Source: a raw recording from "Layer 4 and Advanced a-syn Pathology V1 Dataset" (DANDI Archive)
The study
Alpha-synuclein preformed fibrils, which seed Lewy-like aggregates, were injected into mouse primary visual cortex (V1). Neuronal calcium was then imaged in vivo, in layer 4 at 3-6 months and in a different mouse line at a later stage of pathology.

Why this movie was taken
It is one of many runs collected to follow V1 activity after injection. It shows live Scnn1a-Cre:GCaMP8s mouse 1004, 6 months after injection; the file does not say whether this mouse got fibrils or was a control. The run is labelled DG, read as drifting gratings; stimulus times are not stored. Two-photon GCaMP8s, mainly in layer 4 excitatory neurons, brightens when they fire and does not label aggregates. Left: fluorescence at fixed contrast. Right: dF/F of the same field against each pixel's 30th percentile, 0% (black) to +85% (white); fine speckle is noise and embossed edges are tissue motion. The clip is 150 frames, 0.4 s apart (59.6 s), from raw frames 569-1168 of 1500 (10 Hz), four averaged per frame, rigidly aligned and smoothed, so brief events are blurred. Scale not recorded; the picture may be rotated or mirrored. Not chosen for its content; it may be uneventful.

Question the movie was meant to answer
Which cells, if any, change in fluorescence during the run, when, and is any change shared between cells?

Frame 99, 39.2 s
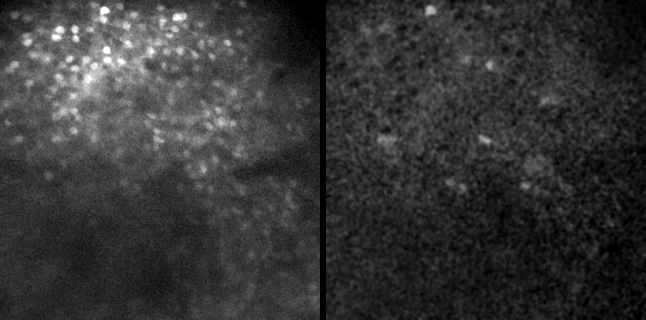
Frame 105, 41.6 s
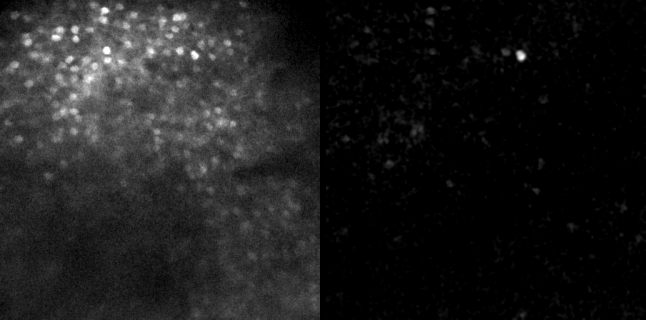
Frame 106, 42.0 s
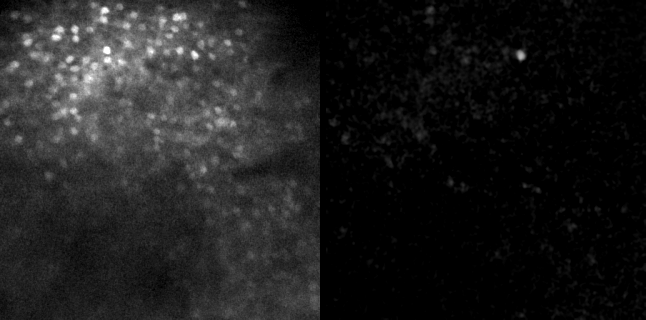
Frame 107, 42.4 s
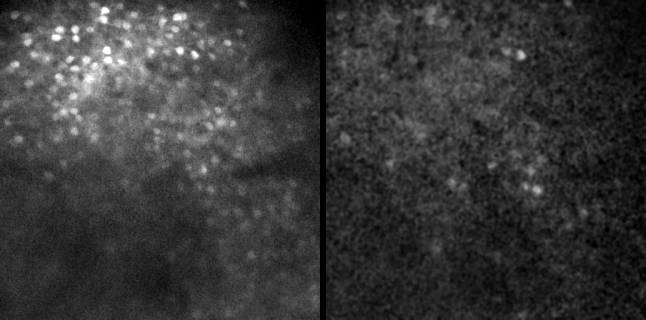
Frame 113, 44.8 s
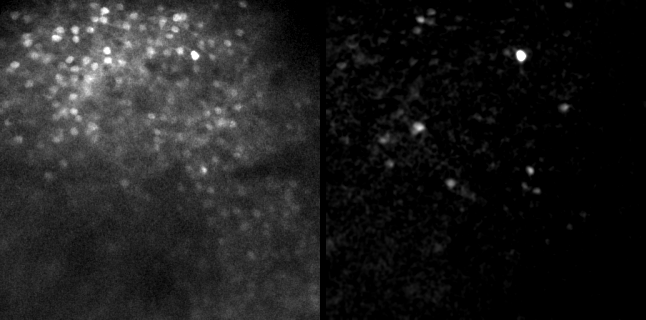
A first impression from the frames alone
One soma fires briefly in two broad waves and is not obvious in the waves between or after. The frames at 39.2 s and 50.8 s show a compact soma at what appears to be the same position, each time as a diffuse wave crosses the field. The notes treat these as two unrelated responders. It is not conspicuous in the 28.4, 42.4 or 53.2 s waves. A cell locked to selected waves would suggest that the waves carry specific input, such as a repeated grating direction, and not just non-specific arousal. That interpretation is inference; two events can coincide by chance.

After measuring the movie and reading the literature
One cell joins some field-wide brightenings, not others
One nerve cell in mouse visual cortex lights up strongly during two field-wide brightenings and more weakly during about three earlier ones, skipping others that are just as large, and nothing measured shows that the two strong events mark a repeated stimulus.

Three decisive tests could not be run: aligning events to grating times, checking arousal, and using the full 10 Hz run. What follows describes one cell in one 60 s clip and does not establish a cause.

The cell is real. The bright spots at 39.2 and 50.8 s lie within one pixel of each other on a soma visible in the mean image. After subtracting the surrounding ring, fluorescence rises 36% and 53% and returns close to baseline in about a second. These look like ordinary brief calcium transients.

The claim that it fires in just two waves needs correction. Weaker events occur at 21.2, 26.0 and, uncertainly, 28.8 s, the last in a wave listed as silent. It is indeed inconspicuous at 42.4, 44.4 and 53.2 s, two of which are larger waves than 39.2 s. That makes simple leakage unlikely.

The cell has an event at 5 of 20 waves, and 5 of 5 events fall within wave windows covering 40% of the clip (p = 0.014). This is stronger than the two-event coincidence (p = 0.16), but it is uncorrected for choosing one cell of 262, and the stricter whole-trace test is not significant (p = 0.17). Fourteen of 48 repeat-event cells show the same overlap, against 6.4 expected, so the cell is not unusual.

Do the two strong waves repeat an input? At those times 7 and 21 cells are active and only this one is shared, close to the 0.6 expected by chance. Without it the patterns correlate -0.01 to 0.07. Five implanted strong shared cells would nearly always have been detected, three not always. Against my reading, the patterns at 21.2 and 26.0 s do resemble each other (0.33-0.34), and one of two measures linked 25.6 and 39.2 s. The detection also misses long-lasting activity. A repeated grating is disfavoured, not excluded. Similar rises in a spontaneous run show that such waves need no grating.

Could processing have made it? Display scaling and the dF/F baseline did not: the soma brightens in the left panel, unsaturated. Rigid alignment leaves at most 0.5 px at these frames. Averaging four frames limits timing to 0.4 s and can make near-coincident events look simultaneous. The 60 s excerpt of a 150 s run may also make chance coincidence look like selectivity.

The record does not report this, and no source paper was found. Coherent, reliable neuropil with variable single cells is known in mouse V1, as is variation in population coupling. What remains is one more example.

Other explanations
1. A repeated grating drives the cell at 39.2 and 50.8 s (about 13%). Decisive test not possible: no stimulus log. For: about 90% of mouse V1 layer 4 cells responded to gratings in one study; its 5 of 5 events in waves. Also for a recurring input at the cell's other events: 21.2 and 26.0 s patterns correlate 0.33-0.34, above 99% of pairs, though only 4.8 s apart, compared with pairs at least 10 s apart; 25.6 and 39.2 s frames gave 0.38 in a check (95% limit 0.20), but only 0.16 (85-93rd percentile) with the a check measure. Against: at 39.2 and 50.8 s this is the only shared cell of 262 (7 and 21 active, 0.6 expected by chance). Patterns without it correlate -0.01 to 0.07, inside the null. The same test detects five implanted strong shared cells in 94-100% of trials and three in 22-89%, so a small or weak shared group could be missed.
2. Chance overlap only (about 10%). For: one cell chosen afterwards, two-event p = 0.16. Against: five-event p = 0.014 (uncorrected).
3. Neuropil leakage (<2% for the two large events, perhaps 20% for 28.8 s). Against: compact peak, absent at larger waves.
4. Motion, focus or two different cells (<2%). Shift <=0.5 px, peaks within 1 px; frame 128 is embossed but frame 129 still shows the cell.
5. Fibril pathology: not testable; injection status unknown, aggregates unlabelled.

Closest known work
PMC5519560 (opened by keyword passages), nearest: mouse V1 layer 2/3 with moving gratings; neuropil coherent and reliable, cells highly variable and filtering out most of the shared signal. Same: shared neuropil change with intermittent somatic participation. Differs: layer 2/3, other indicators, known stimuli, no fibrils. Left as new: only a layer 4-targeted GCaMP8s example, one cell, in a mouse of unknown injection status.
PMC7224697 (opened by passages): neurons differ in population coupling, measurable by calcium imaging, citing Okun et al. 2015. Differs: model plus Allen recordings.
PMC7092962 (opened by passages): high grating responsiveness in mouse layer 4; supports rival 1. Differs: known stimuli, no fibrils.
PMC8643497 (opened by passages): fibril-injected mice, raised activity and whisking-related correlations. Differs: somatosensory layer 2/3, group comparison.
PMC13171287 (not opened, abstract opening): choristers and soloists in macaque V1/V4.

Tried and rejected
Onset period: nothing above shuffle (2.65 s, 0.29 against 0.40), but implanted pulse trains were found in only 2-58% of trials, so this negative is not used as evidence. Waves as one constant light offset: rejected. Matching the cell in the two same-mouse movies: no convincing registration. Control on the visible long-lasting neighbour at (54,194): failed to show its long activity, with high-pass (one event) and without (no frame above z 4, maximum 3.8), because median-scaled z hides cells active for much of the clip. Counts of active or shared cells therefore cover brief events only. Pattern similarity of neighbouring waves (up to 0.58) fades with time separation, so it was not read as stimulus identity.

